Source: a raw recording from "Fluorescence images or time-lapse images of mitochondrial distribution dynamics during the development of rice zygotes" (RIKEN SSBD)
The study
The authors image mitochondria by confocal microscopy in isolated living rice (Oryza sativa japonica) egg cells and zygotes. Egg cells were filmed with or without the actin polymerisation inhibitor latrunculin B.

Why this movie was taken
It is the untreated control for a latrunculin B-treated cell filmed in the same way. It shows one isolated living cell; the file names and the paper's abstract give egg cells for this experiment, although the archive title says zygotes. Two greyscale panels show the same field. Left: fluorescence of PC3 (N-aryl pyrido cyanine 3), a DNA dye used here to stain mitochondrial nucleoids. Right: transmitted light. One focal plane (inferred), so objects can enter or leave focus. 30 frames, 2 s apart, 0 to 58 s (from file names and archive; no printed clock). Each panel is 54 µm wide, 0.105 µm per pixel. No stimulus is recorded. Frames were lightly smoothed and shown at fixed contrast, without registration or bleaching correction, so overall dimming on the left is probably bleaching.

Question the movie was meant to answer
How are the PC3-stained mitochondrial nucleoids distributed in an untreated egg cell, and do they move, and if so how, over about a minute, for comparison with a latrunculin B-treated cell?

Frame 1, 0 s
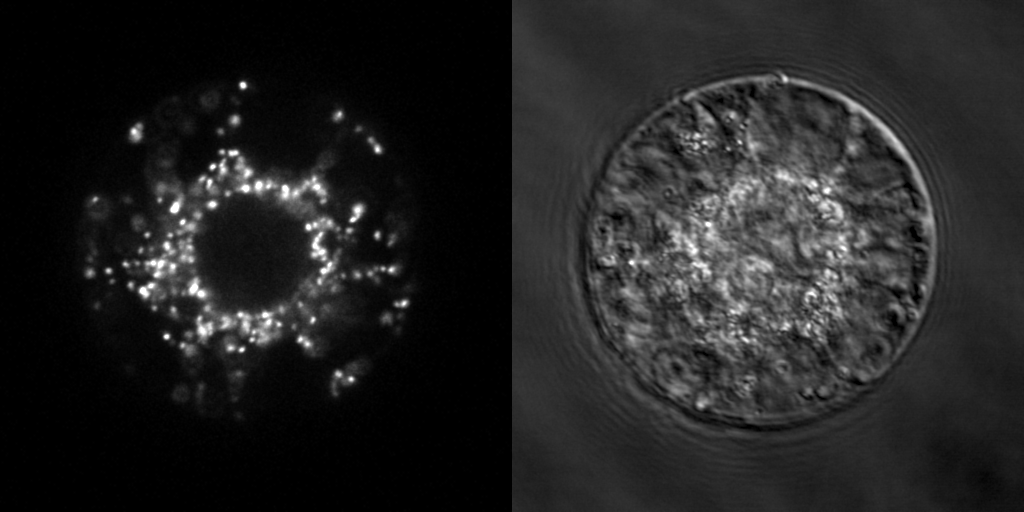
This is an isolated, untreated rice egg cell, about 36 µm across, with an intact, smoothly rounded edge in transmitted light. It is a haploid gamete whose mitochondria would pass to the zygote at fertilization. Each mitochondrion packs its DNA with proteins into nucleoids, which PC3 stains. PC3 marks the DNA rather than the whole organelle, so a spot shows where a mitochondrion is but not its full outline. The closely related dye PC1 also stains plastid DNA [PMC8113587], so a few spots could be plastid nucleoids.

The mitochondria are concentrated around the nucleus: spots crowd a ring bordering a dark, roughly 12 µm disc that is almost certainly the nucleus. Its darkness probably reflects a low dye dose. In other cells PC dyes stain nuclear DNA too, but at very low doses mitochondrial spots predominate, and these cationic dyes tend to accumulate in mitochondria [PMC8113587]. Fewer spots lie toward the cortex, some in radial rows that probably follow thin cytoplasmic strands between vacuoles, which would explain the nearly empty gaps. Blurred spots may be mitochondria outside the focal plane.

In many plant cells, myosins carry mitochondria along actin filaments, and streaming moves them too. This cell provides the baseline for testing, with latrunculin B, whether their arrangement and movement need actin. A single frame gives the arrangement but cannot show motion; radial rows are compatible with actin tracks but do not prove them.

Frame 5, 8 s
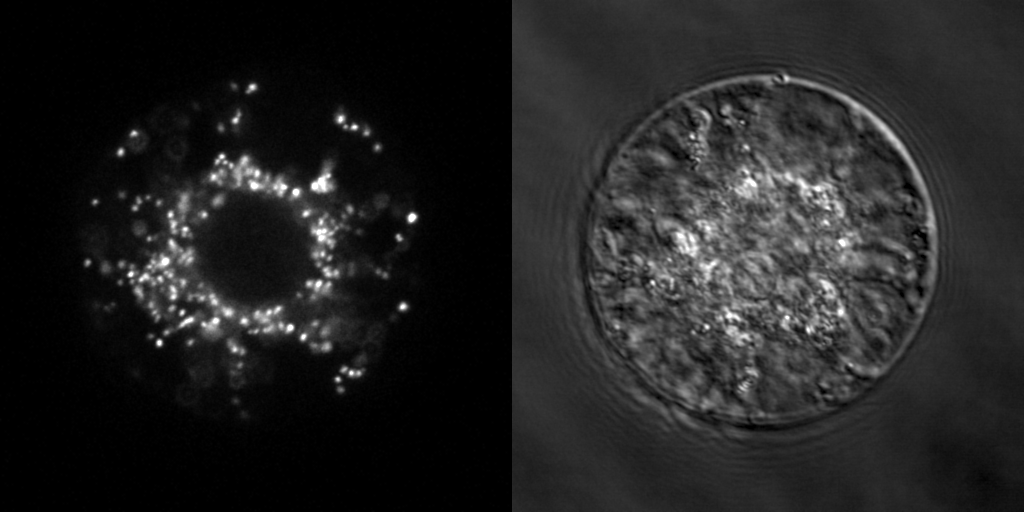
The mitochondria are moving inside a cell whose overall layout holds steady. The nucleus and cell edge stay in place while individual nucleoids change position from one 2 s frame to the next, so the movement is internal rather than drift of the whole cell. The perinuclear ring persists even as its spots regroup, including a tight cluster that gathers at one corner.

Movement is uneven. The radial row reaching from the ring toward the cortex breaks up within about 6 s, whereas a short row near the cortex and several peripheral spots shift only slightly. The clearest traveller leaves a close pair at the cortex after 4 s and runs along the cell edge, covering about 2.3 µm by 8 s, roughly 0.6 µm/s, while its partner stays put. Other mitochondria just outside the ring and at the cortex blur and sharpen nearly in place, which suggests that they also move in depth.

Granules in transmitted light also rearrange, suggesting that the cytoplasm around the mitochondria is moving too. Actin-myosin transport or streaming is the likely driver, which only the latrunculin B comparison can test.

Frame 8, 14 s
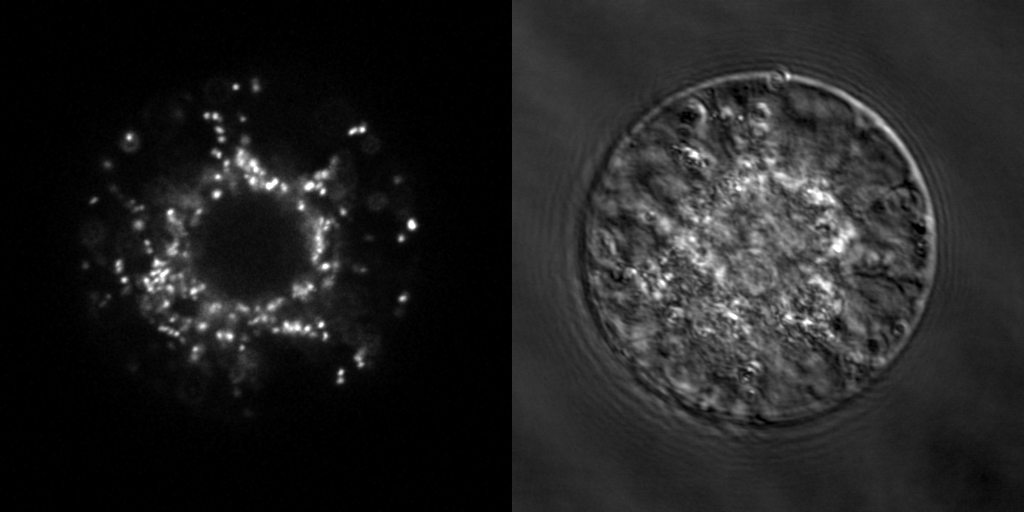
The egg cell keeps its mitochondria around the nucleus while reorganizing them into files, which suggests transport along shared paths as well as local jostling. On one side of the ring, a broad cluster narrows as a file of nucleoids appears just outside it, clearest at 12 to 14 s and reaching about 4 µm toward the cortex. On the opposite side, scattered spots align into a row that leaves the ring at a tangent, and the tight corner cluster loosens into a short outward row. Probably these mitochondria share thin cytoplasmic strands containing actin bundles, although entry from other focal planes could also fill a file.

Cortical mitochondria behave differently from one another. The one running along the cell edge keeps going, covering about 2.6 µm more between 8 and 12 s at roughly 0.5–0.8 µm/s, and is lost to focus by 14 s, while its former partner stays near its place. Elsewhere a four-spot row becomes a bright pair by 10 s, with a blurred spot beside it, then barely changes, while some other cortical spots stay almost fixed. Thin branching boundaries near the cortex also change in transmitted light, so strands between vacuoles are probably remodelling too.

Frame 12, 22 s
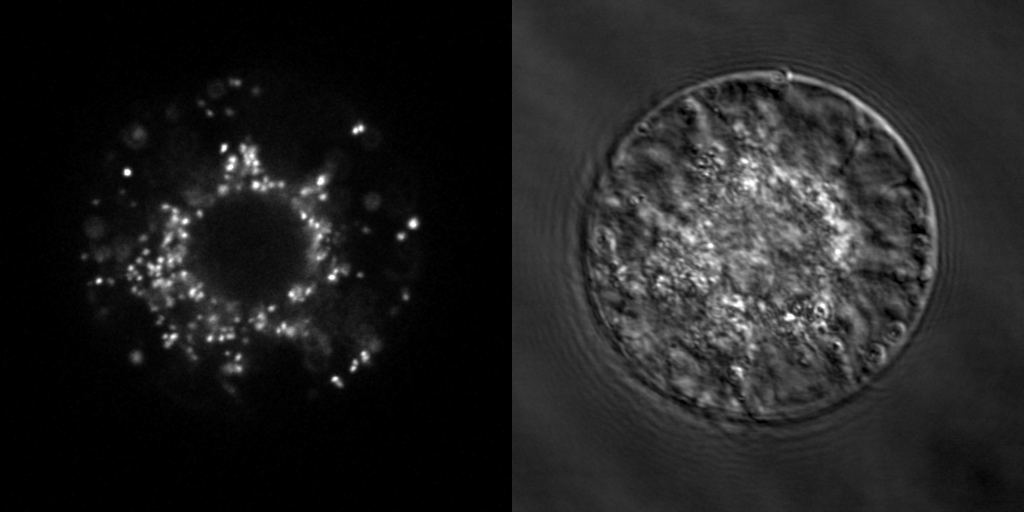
The egg cell's mitochondrial files prove short-lived, while the perinuclear gathering and some spoke positions last longer. The outward file is lost from this plane by 18 s as a compact tuft forms at its base on the ring, suggesting that some mitochondria moved back toward the nucleus and others left focus. The tangential row also loosens and shortens. By contrast, one short spoke stays in place while its spots change and briefly smear along its length, as expected if mitochondria pass along a persisting cytoplasmic strand.

At the cortex, one mitochondrion that seems trackable barely moves until 16 s, creeps inward, then covers about 1.3 µm between 20 and 22 s, roughly 0.6 µm/s. Others spread into a row parallel to the cell edge, while a nearby pair elsewhere hardly moves. This stop-and-go, independent behaviour probably reflects intermittent myosin-driven transport on actin; uniform streaming alone would explain it less well.

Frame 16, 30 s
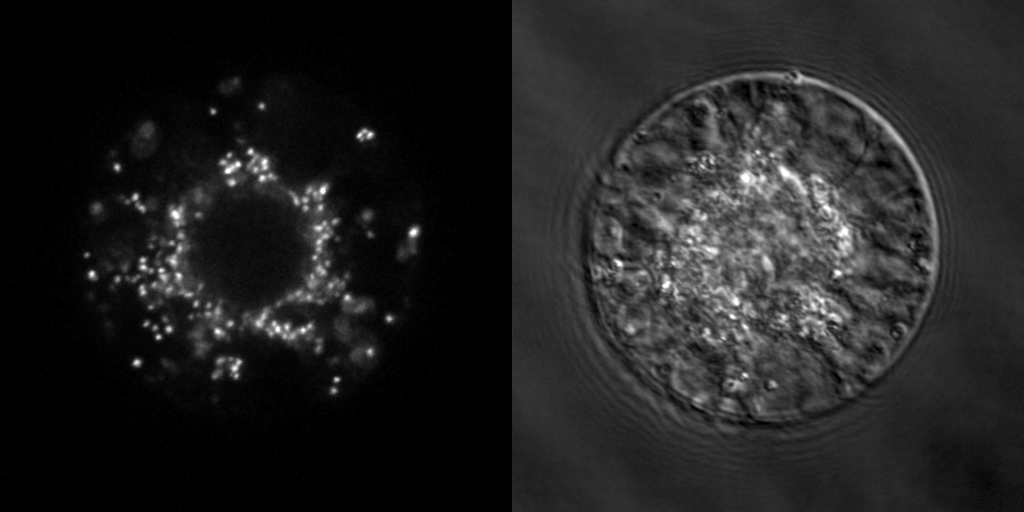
The cytoplasm around the nucleus is being redrawn into strands, and the mitochondria reveal its new layout. On one side of the ring, a short spur lengthens by roughly 1–2 µm between 22 and 28 s, then its tip blurs, so the leading mitochondria probably left the focal plane. Just beside it, nucleoids close a gap along the nuclear edge while a second row diverges from it. By 30 s the two rows border an almost empty pocket, probably a vacuole with mitochondria confined to the thin cytoplasm around it. The tuft meanwhile divides into two clusters, whereas the neighbouring spoke keeps its place as its spots change.

Mitochondria near the cortex remain less coordinated. One row gathers, then blurs out of plane. The stationary pair resolves into four or five nucleoids that shuffle without travelling; the earlier "pair" was therefore probably several overlapping nucleoids. Such local tethering beside moving neighbours is compatible with actin-based control, but does not demonstrate it.

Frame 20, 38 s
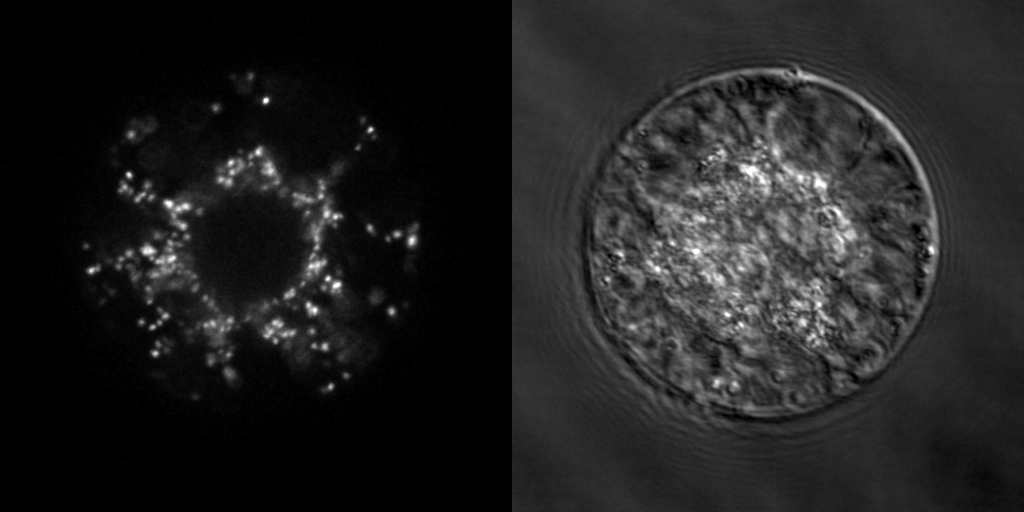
Mitochondria parked near the cortex are joining radial routes between the periphery and the nucleus, so the static clustering seen earlier was temporary. The compact cortical group that had only shuffled spreads into a loose file, and by 38 s a faint line of signal runs from the perinuclear ring toward it. Another cluster draws out into a file back to the ring. Both probably mark cytoplasmic strands entering the plane or filling with mitochondria.

A third group forms a row reaching the cortex by 34 s and holds that line to 38 s while spacing shifts, as expected for a shared track, probably actin. Meanwhile the tangential row shortens into a cluster and the divided tuft rejoins as an arch, with the ring preserved throughout.

In transmitted light, a smooth rounded compartment becomes clear by 38 s where nucleoids are nearly absent, supporting the idea that vacuoles confine mitochondria to the cytoplasm between them.

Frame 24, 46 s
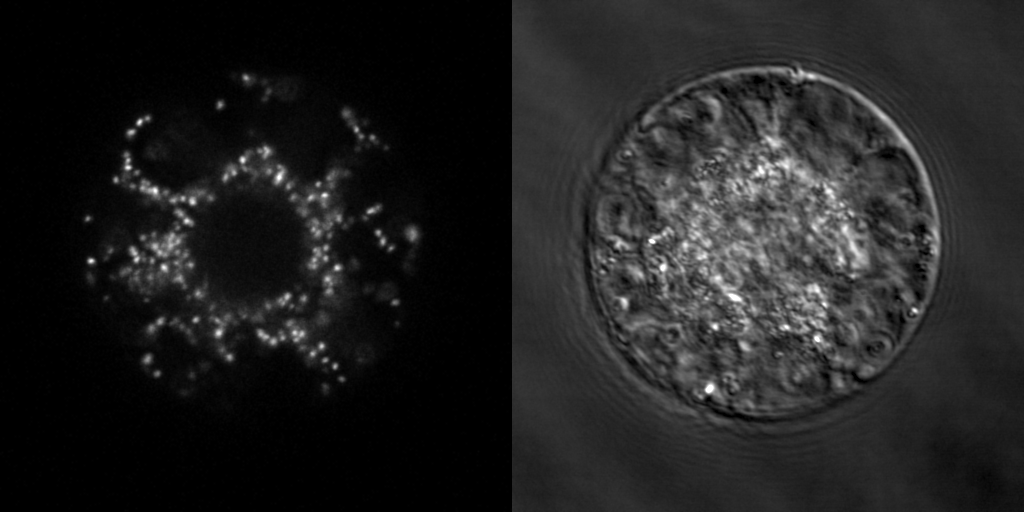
The egg cell repeatedly opens and closes mitochondrial routes between nucleus and cortex, keeping the perinuclear ring while the paths change. One cortical cluster joins the ring by 40 s; its nucleoids then string out into a file that, by 46 s, curves from the ring to the periphery around an almost empty pocket. They probably occupy thin cytoplasm stretched around a vacuole. Elsewhere, a file linking ring and cortex is most continuous at 42 s, then breaks into short segments by 46 s, while the faint link seen at 38 s fails to fill.

Another spoke extends outward with a smeared tip at 40 s and shortens by 42 s, when a bright nucleoid appears nearer the cortex. If this is the former tip, it moved at roughly 0.6 µm/s before leaving focus. By contrast, a neighbouring cluster draws out more gradually into an outward row. Such different timing fits transport along separate, probably actin-based tracks, with strand remodelling and focus changes also contributing.

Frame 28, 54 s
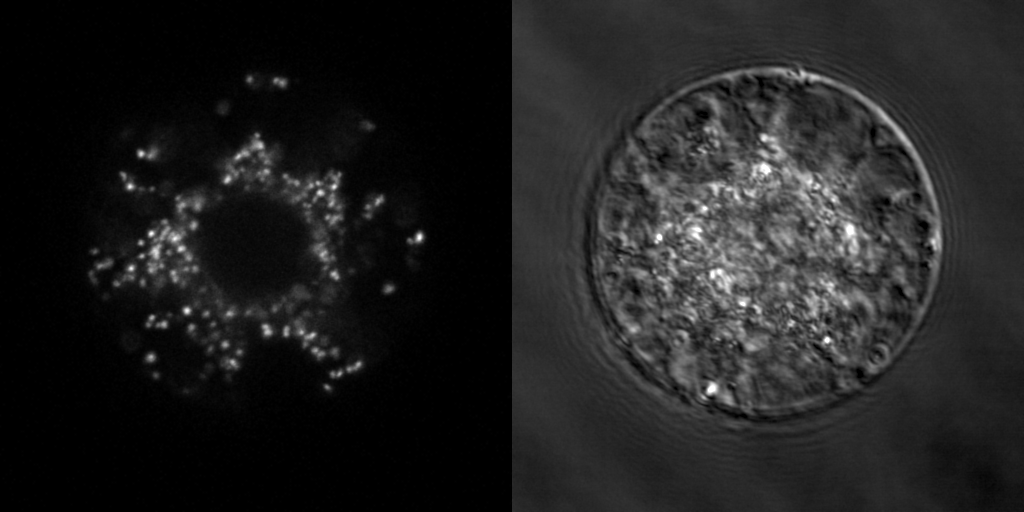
The mitochondrial routes are turning over again: the file curving around the empty pocket lasts only seconds. It thins from about 50 s, and by 54 s only a small remnant stays near the cortex, separated from the ring. A second small group beside it is new to this plane: it sharpens from a blur at the pocket's edge while drifting outward, so mitochondria probably also occupy cytoplasm above or below the presumed vacuole. Another spoke reaches toward a cortical row at 48–50 s but retracts into a compact cluster, while that row gathers and fades to one blurred spot, probably leaving focus.

Elsewhere, the arch on the ring fills into a pointed tuft, and an outward row bends along the periphery, bordering a clearer dome-shaped gap that probably marks a vacuole. One cortical group stays almost fixed throughout, so some mitochondria remain parked, perhaps anchored, while the routes around them are remodelled.

In transmitted light, a granular clump separates by roughly 2 µm from the central cytoplasm, with no matching nucleoid group. Other organelles are therefore probably moving too, as expected if streaming or strand remodelling adds to actin-myosin transport of individual mitochondria. The perinuclear ring remains, though locally uneven, suggesting that exchange with the periphery does not abolish the gathering around the nucleus.

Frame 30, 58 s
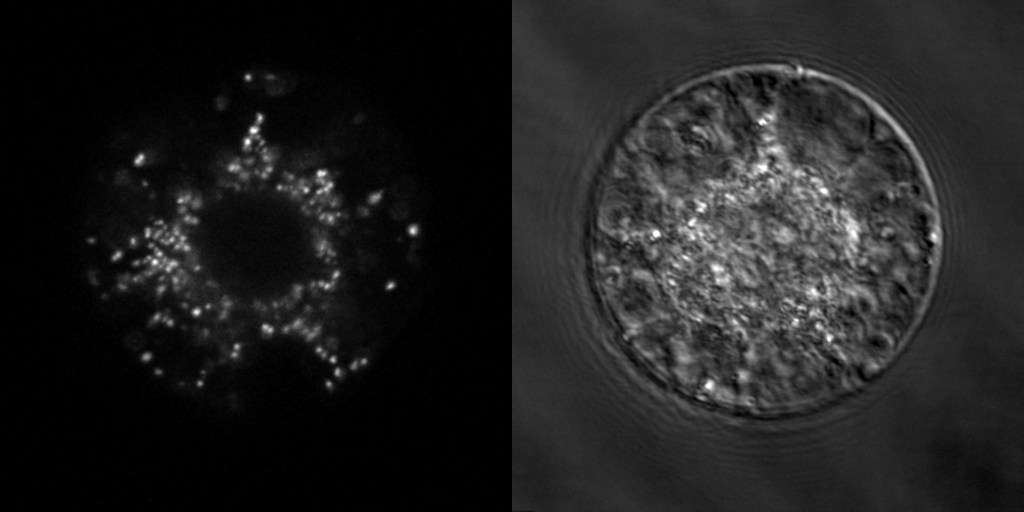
The egg cell is sending mitochondria outward along a cytoplasmic strand. The pointed tuft on the ring lengthens into a narrow spoke, its tip advancing about 1.6 µm in 4 s relative to the cell, roughly 0.4 µm/s. In transmitted light, a faint line already ran at the matching position between two smoother regions, probably vacuoles, and it fills with granules at 56 and 58 s, just as the nucleoids arrive. This is the best support so far that spokes are strands carrying mitochondria and other organelles. The strand seems to have been there before its cargo, although it may also thicken or tilt into focus.

Elsewhere, a cluster on the opposite side of the nucleus thins to a few nucleoids beside the dome-shaped gap, while one of two neighbouring cortical groups blurs out of plane. Other cortical nucleoids barely shift. The granular clump that separated earlier also blurs, so part of its apparent displacement may have been movement in depth.

Over the minute, this untreated cell keeps its mitochondria gathered around the nucleus while individual routes form and dissolve within seconds. Whether actin drives the movement, maintains the gathering, or both remains for the latrunculin B comparison.

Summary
The egg cell holds most of the mitochondria in this plane around the nucleus while a smaller, changing population moves through the cytoplasm toward, away from or along the cortex. PC3-stained nucleoids ring the dark nucleus from 0 to 58 s, but the paths leaving this ring form and dissolve within seconds. An outward file present at 14 s is gone by 18 s. A file curving around an empty pocket at 46 s has largely broken up by 54 s, and a spoke extends about 1.6 µm between 54 and 58 s. These paths are probably thin cytoplasmic strands between vacuoles, since smooth compartments in transmitted light border some of them, and a faint line at the last spoke's position fills with granules as the nucleoids arrive. Some cortical mitochondria barely move for seconds, while others travel at about 0.5–0.8 µm/s, the clearest running nearly 5 µm along the cell edge from 4 to 12 s. Mitochondria near the tip of Arabidopsis root hairs, where movement depends on actin and myosin, average 0.64 µm/s [PMC2694364]. Myosin transport or streaming could act here; strand remodelling probably contributes, and focus changes explain some disappearances.

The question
The movie answers the distribution and movement clearly, and the mechanism only partly. Mitochondrial nucleoids concentrate around the nucleus in every frame, with fewer in radial files and small cortical groups. They move, unevenly: some jostle in place, some stop and go, and others form files that extend, retract or bend (4–12, 14–18, 20–22, 38–46 and 54–58 s). The whole cell drifts by less than about 1 µm over the minute, which cannot explain such independent changes. Speeds are rough because identical spots, 2 s sampling and one focal plane make tracking uncertain. This control alone cannot show actin dependence. In the single latrunculin B-treated cell filmed the same way, nucleoids lie mostly away from the nucleus and their pattern changes more slowly (correlation between frames 2 s apart 0.69, against 0.44 here). That fits a need for actin in both movement and gathering, but one cell of each kind, in one plane, cannot establish it.

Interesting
1. The nucleus stays dark although PC3 binds DNA. The darkness is clear; its cause is a guess. A low dye dose is the likeliest explanation, because PC dyes do stain nuclei in other cells while mitochondrial spots predominate at very low doses, and the cationic dye accumulates in mitochondria [PMC8113587]. Less accessible chromatin is an alternative. Raising the PC3 dose, and depolarizing mitochondria with an uncoupler, would test this.

2. The perinuclear gathering is lopsided: one flank stays broad and dense at 0, 14, 46 and 58 s while its spots rearrange. It could reflect cell polarity, or simply vacuole positions in this plane. I am moderately sure of the asymmetry, but not of its meaning. Three-dimensional imaging of many cells, with orientation in the ovule recorded before isolation, would test it.

3. Mitochondrial routes seem to follow the space left by vacuoles, as at 46 and 58 s. Vacuole remodelling may therefore open and close routes, or moving cytoplasm may reshape vacuoles. At 54–58 s a faint strand seems to precede its cargo, but this is one case. I am moderately sure of the association. Faster imaging with tonoplast, actin and mitochondrial markers would show which changes first.

